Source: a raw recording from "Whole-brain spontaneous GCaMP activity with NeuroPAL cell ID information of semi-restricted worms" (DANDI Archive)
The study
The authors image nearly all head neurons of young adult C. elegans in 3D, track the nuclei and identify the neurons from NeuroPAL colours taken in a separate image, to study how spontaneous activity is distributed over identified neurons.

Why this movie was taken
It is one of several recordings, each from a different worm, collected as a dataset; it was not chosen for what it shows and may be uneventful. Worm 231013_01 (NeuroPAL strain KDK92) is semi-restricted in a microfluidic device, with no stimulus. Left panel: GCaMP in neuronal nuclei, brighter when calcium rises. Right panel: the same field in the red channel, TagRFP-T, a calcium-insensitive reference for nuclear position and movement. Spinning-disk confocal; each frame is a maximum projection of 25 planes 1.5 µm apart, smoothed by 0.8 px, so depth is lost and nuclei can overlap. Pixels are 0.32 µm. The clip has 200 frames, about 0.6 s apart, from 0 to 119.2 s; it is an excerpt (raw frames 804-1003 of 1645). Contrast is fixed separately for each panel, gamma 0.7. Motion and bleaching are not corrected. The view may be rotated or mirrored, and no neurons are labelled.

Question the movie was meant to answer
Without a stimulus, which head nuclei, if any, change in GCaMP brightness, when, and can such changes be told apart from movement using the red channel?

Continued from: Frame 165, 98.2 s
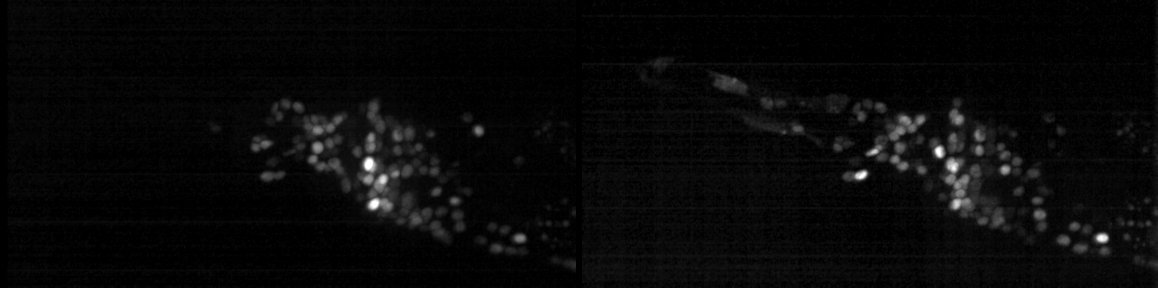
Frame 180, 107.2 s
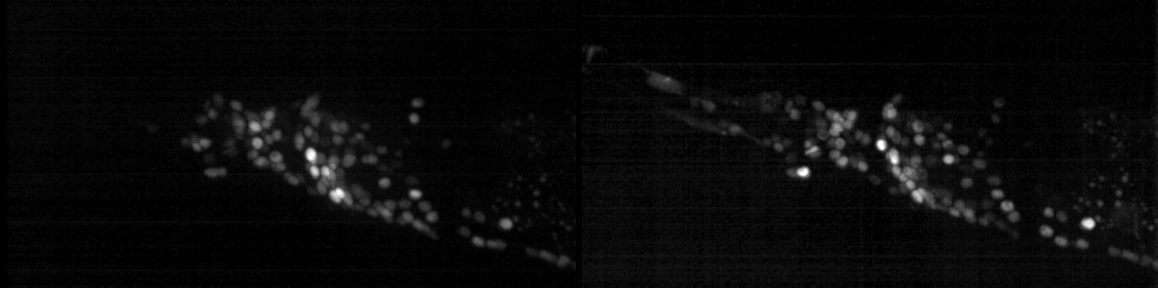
The ventral group recruits two more members for a few seconds while its third neuron weakens. A nucleus lying between the third neuron and its earlier, moderately bright neighbour gains GCaMP from about 100 s and outshines the third by 104.8 s. The nucleus beside the second neuron climbs from about 97 s, more than doubles by 104 s, then declines. TagRFP-T changes much less at both sites, and both nuclei can be told apart as they brighten, so real depolarization is likely. The third neuron dims over the same seconds with its TagRFP-T nearly steady. The first stays bright. The dorsal nucleus that was rising peaks near 99-100 s at about half its earlier maximum and falls back by 102 s. The group is therefore sustained as a whole, while its members change.

The worm meanwhile stretches briefly, retracts deeply and restretches. Around the presumed ring, nuclei advance about 10 µm between 99.4 and 100.6 s, slip back about 19 µm by 102.4 s, then advance about 30 µm, mostly after 104.2 s, whereas the cord nuclei advance only about 8 µm. Muscle relaxation and cuticle recoil again probably lengthen the neck. The paired dorsal nuclei now align during extension, so alignment marks passing at an intermediate length, not shortening itself.

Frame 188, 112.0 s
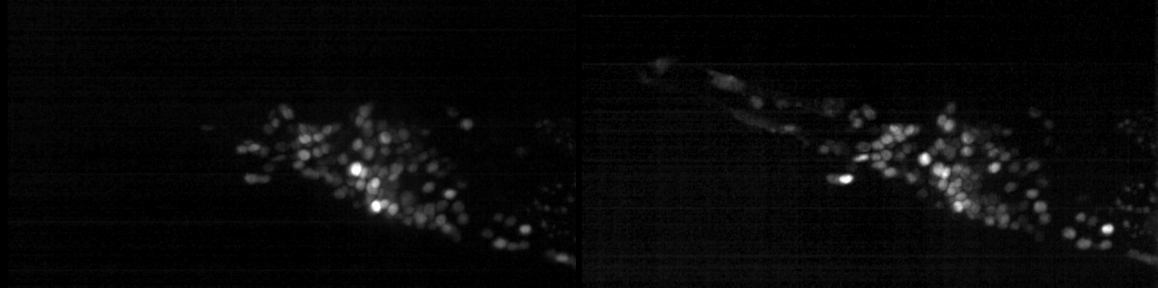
The worm briefly completes its stretch, then slips back and shortens its neck again. The head advances about 6 µm by 107.8 s, but by 109.0 s head and cord nuclei have moved rearward by about 5-6 and 5 µm, mostly as a unit. The head then creeps back and finally jumps about 8 µm between 111.4 and 112.0 s while the cord stays nearly still, as expected from lengthwise muscle contraction along the neck. The paired dorsal nuclei swap order during this jump, supporting passing at intermediate length.

The first ventral neuron stays bright in GCaMP. Its site is also bright in TagRFP-T, partly from a nucleus touching it, but TagRFP-T was about as strong there before 50 s, when GCaMP was low, so strong expression alone cannot explain its prominence. The third neuron regains its brilliance by about 111 s, while the middle nucleus beside it and the one beside the second neuron fade. The late recruitment was therefore brief. A nucleus dorsal to the chain brightens modestly, too weakly to show that the opposing group is returning. The ventral state thus persists about 56 s after onset.

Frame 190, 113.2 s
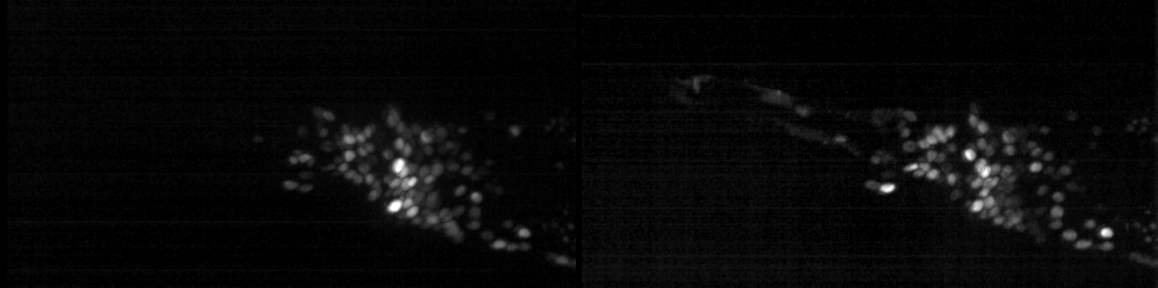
The worm carries its renewed retraction through, with neck shortening now rapid and the trunk anchored. Neurons around the presumed nerve ring move rearward about 14 µm, roughly evenly over the two steps, with the foremost nuclei close behind. The third ventral neuron moves only about 5 µm, and the cord nuclei hardly at all. The first ventral neuron therefore draws level with the third along the body. This compression again fits lengthwise contraction of body-wall muscle against a trunk held in place. The nose also tips ventrally by about 6 µm as it retreats, probably from uneven muscle tension. The paired dorsal nuclei keep separating in their swapped order, as expected if neck length sets their relative positions.

The first and third ventral neurons stay brightest in GCaMP, the nuclei beside the third stay moderate, and TagRFP-T shows no clear change at these sites. The dorsal nucleus prominent at 53.9 s is slightly brighter in GCaMP than a few seconds ago, but too weakly to call a rise. The ventral state again persists through a retraction, though an interval this short could miss a delayed response.

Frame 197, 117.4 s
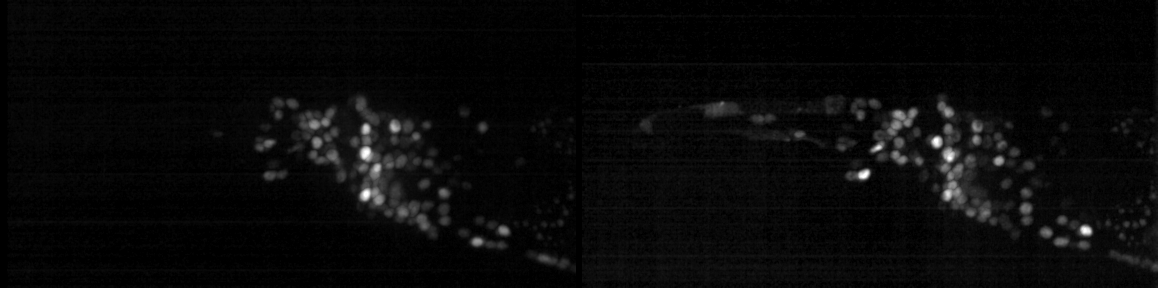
Dorsal neurons behind the ring raise their calcium while the ventral group is still active. The nucleus prominent at 53.9 s roughly doubles its GCaMP between 113.8 and 117.4 s, nearly to its earlier peak. From about 115 s the dorsal nucleus that brightened near 10 s rises as well, and the more posterior of the two nuclei prominent at 53.9 s begins to follow from about 116 s. TagRFP-T changes far less at all three. The first and third ventral neurons stay prominent in GCaMP, so the two groups are now active together rather than exchanging states, at least so far.

The worm meanwhile finishes its retraction, sweeps its nose ventrally, then stretches forward with the trunk following. By 113.8 s the ganglia slip back another 5 µm and the cord nuclei 2-3 µm. The nose swings ventrally by roughly 15 µm between 113.2 and 114.4 s, continuing after the ganglia stop, so bending again runs on separate timing from shortening. Uneven head-muscle tension probably causes it, though the device could deflect the nose. From 115.0 s everything advances. Nuclei around the presumed ring end about 15 µm forward of their rearmost position and the cord nuclei about 9 µm, fitting neck-muscle relaxation and recoil combined with body translation.

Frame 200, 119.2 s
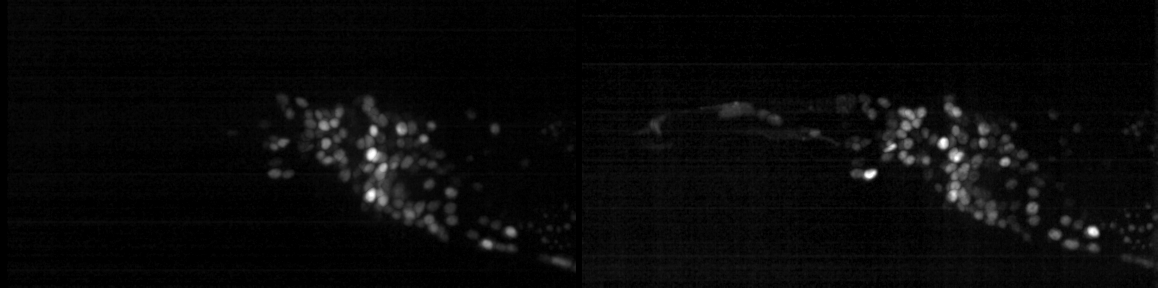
The dorsal neurons hold or extend their new calcium rise as the worm ends its stretch. The nucleus prominent at 53.9 s stays high in GCaMP, the dorsal nucleus that brightened near 10 s holds most of its increase, and the more posterior nucleus of the 53.9 s pair keeps rising to the last frame, all without matching TagRFP-T changes. The first and third ventral neurons stay prominent and the second moderate, so about 63 s after onset no switch-off of the ventral state is seen. If the dorsal and ventral groups oppose each other, they are not strictly exclusive; this could be the start of a switch whose second half falls after the clip, or two inputs acting independently. Their motor roles stay unresolved without cell identities.

The worm slips back slightly, probably as low lengthwise muscle tension returns. The head leads: neurons around the presumed nerve ring slide rearward about 2 µm, mostly by 118.0 s, while the cord nuclei wait until the final step and then shift back by nearly 2 µm. The neck ends at nearly the same length, so this is a small whole-body slip in two stages. The movie stops too soon to show whether another retraction follows.

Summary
The worm's head neurons surround the nerve ring, where their synapses shape motor output. Body-wall muscle probably shortens the neck, and relaxation with cuticle recoil lengthens it. The head retracted near 8-13 s, 28-32 s and 40-42 s, swung by smaller amounts until about 55 s, then made larger repeated cycles from about 76 s. Head ganglia usually moved further than cord nuclei, so the neck changed length, with smaller whole-body slides. Ventral nose bending sometimes ran on separate timing, as around 89 and 114 s.

A dorsal nucleus and one neuron behind the presumed ring raised their calcium between about 5 and 13 s, then faded. Two other nuclei there rose from about 43-46 s and fell after 54 s, as ventral neurons activated with staggered time courses between 54 and 69 s. The first and third stayed prominent to 119.2 s, outlasting many movements, although the third weakened near 107 s and recovered. Two further ventral nuclei joined briefly around 97-109 s. From about 112 s dorsal nuclei rose again while the ventral group stayed active. This fits a slow network state lasting at least a minute, with faster head movements during it.

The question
Mostly answered for the larger changes. Some nuclei do change GCaMP brightness without a stimulus. The strongest case is the ventral group: followed individually, the first nucleus rises about fivefold between 50 and 58 s and the third about fourfold by 70 s, while TagRFP-T at both sites stays within roughly a quarter of its level. The first site was equally bright in TagRFP-T before its GCaMP rose, so expression alone cannot explain it. Both reach the top of the display range, so their peak size and small later dips cannot be read. The dorsal rises at 5-12, 43-54 and 112-119 s also lack matching TagRFP-T changes. The neuron peaking at 13.2 s is probable but weaker, because its TagRFP-T is very dim. Changes within crowded, overlapping nuclei remain uncertain. Tracked 3D GCaMP/TagRFP-T ratios are needed.

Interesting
1. Ventral neurons activated at different speeds and stayed active. The first clearly led, reaching half its visible rise near 55 s; the second and third began together near 56-57 s but reached half near 59 and 65 s. This could be recruitment through synapses or gap junctions, or different responses to shared input. I am confident of the sustained rise and of the first neuron's lead. NeuroPAL identities, 3D traces from the full recording, and silencing the first neuron would test it.

2. The dorsal pair fell as the ventral group rose at 54-59 s, suggesting competing states, yet from 112 s the pair rose while ventral neurons stayed bright. In other work on trapped worms, AVA and RME neurons show long, anticorrelated activity (PMC13661047), but no cell here is identified. I am fairly sure of both observations and unsure whether the groups inhibit each other. Correlations among identified neurons across worms, and the frames after this clip, would test it.

3. The neck shortened further in the last cycles. The distance from the foremost bright nucleus to the brilliant cord nucleus fell to about 73 µm at 12.6 s, 83-86 µm in the next retractions and 67 µm at 114.4 s, whereas most full stretches reached 98-106 µm as late as 110 s. The final stretch stopped near 74 µm. Muscle tone may have risen late, or the head may have bent in depth. The projected distances are clear, their cause is not. Measuring 3D body length alongside muscle calcium would separate these.

